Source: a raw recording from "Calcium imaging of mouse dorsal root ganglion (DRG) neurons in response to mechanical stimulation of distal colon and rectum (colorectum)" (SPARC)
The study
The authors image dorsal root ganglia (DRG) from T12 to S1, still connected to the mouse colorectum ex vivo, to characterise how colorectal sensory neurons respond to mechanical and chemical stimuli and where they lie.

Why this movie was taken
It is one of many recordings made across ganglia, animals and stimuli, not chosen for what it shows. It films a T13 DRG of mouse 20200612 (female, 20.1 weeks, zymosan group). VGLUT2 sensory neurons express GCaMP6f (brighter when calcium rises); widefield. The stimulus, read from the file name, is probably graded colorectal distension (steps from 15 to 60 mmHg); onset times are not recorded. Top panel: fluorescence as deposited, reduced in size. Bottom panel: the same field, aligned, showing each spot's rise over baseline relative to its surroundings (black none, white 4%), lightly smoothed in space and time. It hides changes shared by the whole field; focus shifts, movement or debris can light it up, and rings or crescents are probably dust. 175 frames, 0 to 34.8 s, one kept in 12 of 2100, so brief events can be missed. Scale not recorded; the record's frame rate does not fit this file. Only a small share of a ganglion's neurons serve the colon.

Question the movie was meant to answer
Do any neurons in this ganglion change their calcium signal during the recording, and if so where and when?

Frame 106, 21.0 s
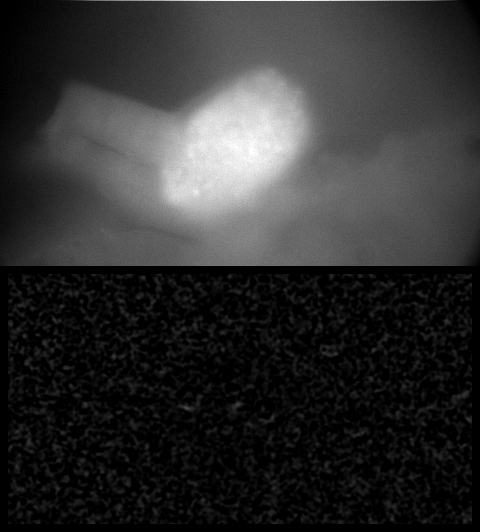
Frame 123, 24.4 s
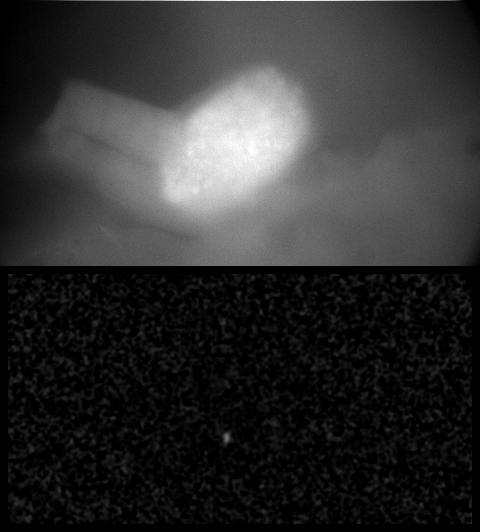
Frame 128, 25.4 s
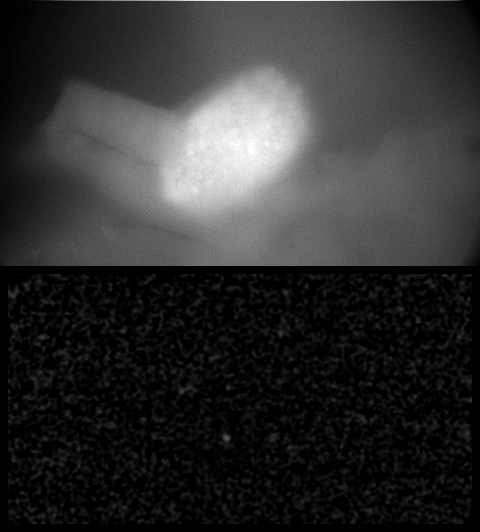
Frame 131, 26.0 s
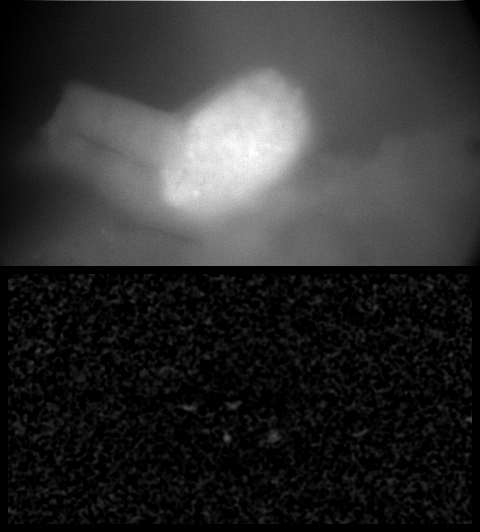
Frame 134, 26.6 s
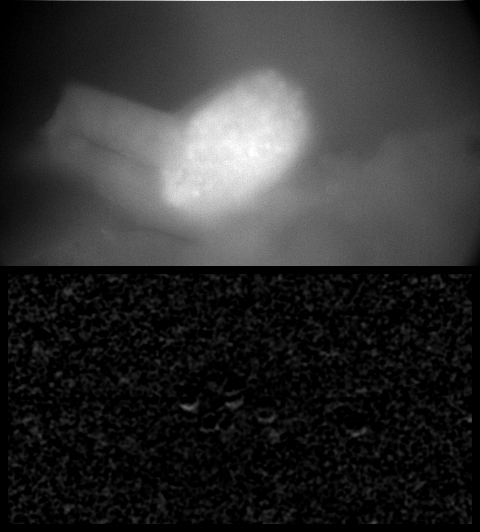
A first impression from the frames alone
A mid-ganglion neuron raises its calcium late in the third pull and outlasts the release. The frames show a compact, soma-sized spot that is absent at 21.8 s, visible at 22.8 s, strong at 23.8 to 24.8 s, about half by 25.4 s and a trace by 26.6 s. The earlier notes put the raw rise at about 3%. It grows while the tissue is still and stays on the same tissue through the release at 24.4 s, so calcium is a better explanation than movement. The onset comes nearly three seconds into the third probable step, and the signal persists for more than a second afterwards. This is later than a simple tension-gated response would be. Inference: it could be a high-threshold colonic afferent with a delayed, outlasting discharge, a cell driven by a slow gut contraction evoked by stretch, or an irregular spontaneous firer. A site within a soma's width rose at the same time in another distension recording, but this site also lights up in a shear recording.

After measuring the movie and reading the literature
Gut-stretch neuron fires late, same moment twice
In one mouse sensory ganglion, a nerve-cell-sized spot brightened about three seconds into the third of four gut stretches, and a spot about one cell-width away did so at the same moment in a second run (2 of 2 distension runs of this ganglion), with no comparable rise at the fourth, strongest stretch; whether it is the same cell, and why it is late, is untested.

The tests that matter most could not be run: there are two distension runs of this ganglion, no pressure record, no shuffled step order, and one frame kept in twelve.

A sensory neuron that reports gut stretch would be expected to fire soon after the stretch and harder as it grows. The neuron here does neither. A soma-sized spot rises about 3.5% while its ring stays flat. It moves with the tissue when the field jumps 1.9 px at release. Tissue motion shows four graded steps. The spot reaches half-height at 23.0 s, 3.5 s into the third step. It is already falling at release and is gone by about 26.6 s, so "outlasts the release" may be indicator decay, although its half-decay (2.8 s) exceeds that of five other events (0.6-1.6 s, two truncated).

The useful result is the repeat, in 2 of 2 runs. In the other distension run a spot 6.5 px away reaches half-height at 23.0 s. No time shift (0 of 166) and no other ganglion box (0 of 76) matches as well. The microscope can film two planes at once, but the same sensor pattern in both files shows that one camera took them in turn. Whether this is one neuron at two depths or two neighbours is open.

Several measurements went against me. Dust crescents also repeat between runs: of 12 listed sites, this spot and two crescents beat every shift. The spot differs from dust in rising during a hold, after 2.8 dark seconds at the same displacement. At step 4 there is a small early rise here (+0.78 +/- 0.17%) and none in the other run (0.00 +/- 0.08%). The site is also active during and before shear flow, and neither of two shear runs matches in time.

Alignment, smoothing or averaging could shift the size of the signal but is unlikely to have made it: raw soma values show it, and odd and even frames each show it. Decimation cannot create a 4-s event, but hides its spikes.

The nearest paper opened, PMC7991386, classifies neurons by the pressures they answer; its high-threshold class answers 30, 45 and 60 mmHg. This response does not fit, and I found no delayed, one-step response in the passages read or in eight searches. Seen: a late rise at the same time in 2 runs of one ganglion of one zymosan-group mouse. Untested: colonic identity, cause and generality. A delayed contraction is possible, since the 2021 Krebs recipe lists no nifedipine, but nothing here shows it. Full-rate stacks, repeated and shuffled steps, gut diameter and nifedipine would decide.

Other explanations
1. Irregular spontaneous firing, about 25%. For: shear Lyr2_3_S has an event at this site at 18.3-20.4 s and raised signal before flow; other somata fire at unrelated times; only two runs. Against: equal half-rise in 2 of 2 runs, 0 of 166 time shifts as good.
2. Two neighbouring neurons rather than one seen at two depths, about 40% within the main explanation. For: each movie is nearly dark at the other's position (0.10% and 0.21-0.37%). The stimulus locking would remain.
3. High-threshold colonic afferent as the authors define it (30, 45 and 60 mmHg), about 8%. Against: no rise at step 2 in either run; step 4 gives at most +0.78% early here and 0.00 +/- 0.08% in Lyr1_2. Fatigue or adaptation could hide a response.
4. True after-discharge, about 30%. For: half-decay 2.8 and 2.0 s against 0.6-1.6 s for five other events, including 0.8 s at this site in shear, but two of the five were already under way at movie start; single-spike duration in the paper 1.31 s. Against: decline precedes release; summed spikes decay slowly.
5. Motion, focus or dust, about 4%. For: dust also repeats between runs. Against: see observation details.
6. One trial filmed by two cameras, under 3%.

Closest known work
Nearest: PMC7991386 (opened, passages). Same laboratory, preparation, stimulus and T13 ganglia; neurons are sorted by which pressures they respond to. Left as new: a delay of about 3 s within a step, and a response at one intermediate step without a comparable one at the next.
PMC6513768 (opened, passages): same method in L5-S1; GCaMP6f returns to baseline in 1-2 s, near-threshold afferents fire few spikes over seconds, which could partly explain a late, sparse response. Its Krebs has nifedipine; the PMC7991386 recipe lists none.
PMC3791392 (passages): maintained stretch drives ongoing firing of spinal afferent endings in mouse colon with contraction blocked; not delayed.
PMC4983623 (passages): splanchnic LT, WDR and HT units to ramp distension; no delayed hold response seen.
PMC3995067 (abstract only): distension or contraction drives gut nociceptors.

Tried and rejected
Opposite-sign motion in Lyr1_2 as proof of separate trials: rejected, because the depositors had motion-corrected that stack from about 13.5 s (black borders, moving dust); recovered motion is compatible with the main movie. Replaced by the sensor-pattern test.
Cross-movie correlation as proof of calcium: rejected, because dust crescents pass it too.
Fitted onsets as primary timing: demoted, parameter at bound; half-rise used.
Second site (174, 272) near 25-26 s: under 1%, no match in Lyr1_2.
Tissue creep as cause: too small.
Corrections to my first report: separation 6.5 not 6.6 px; five, not four, comparison events; eight, not nine, searches.
A check failed and a check returned nothing; both were rewritten.

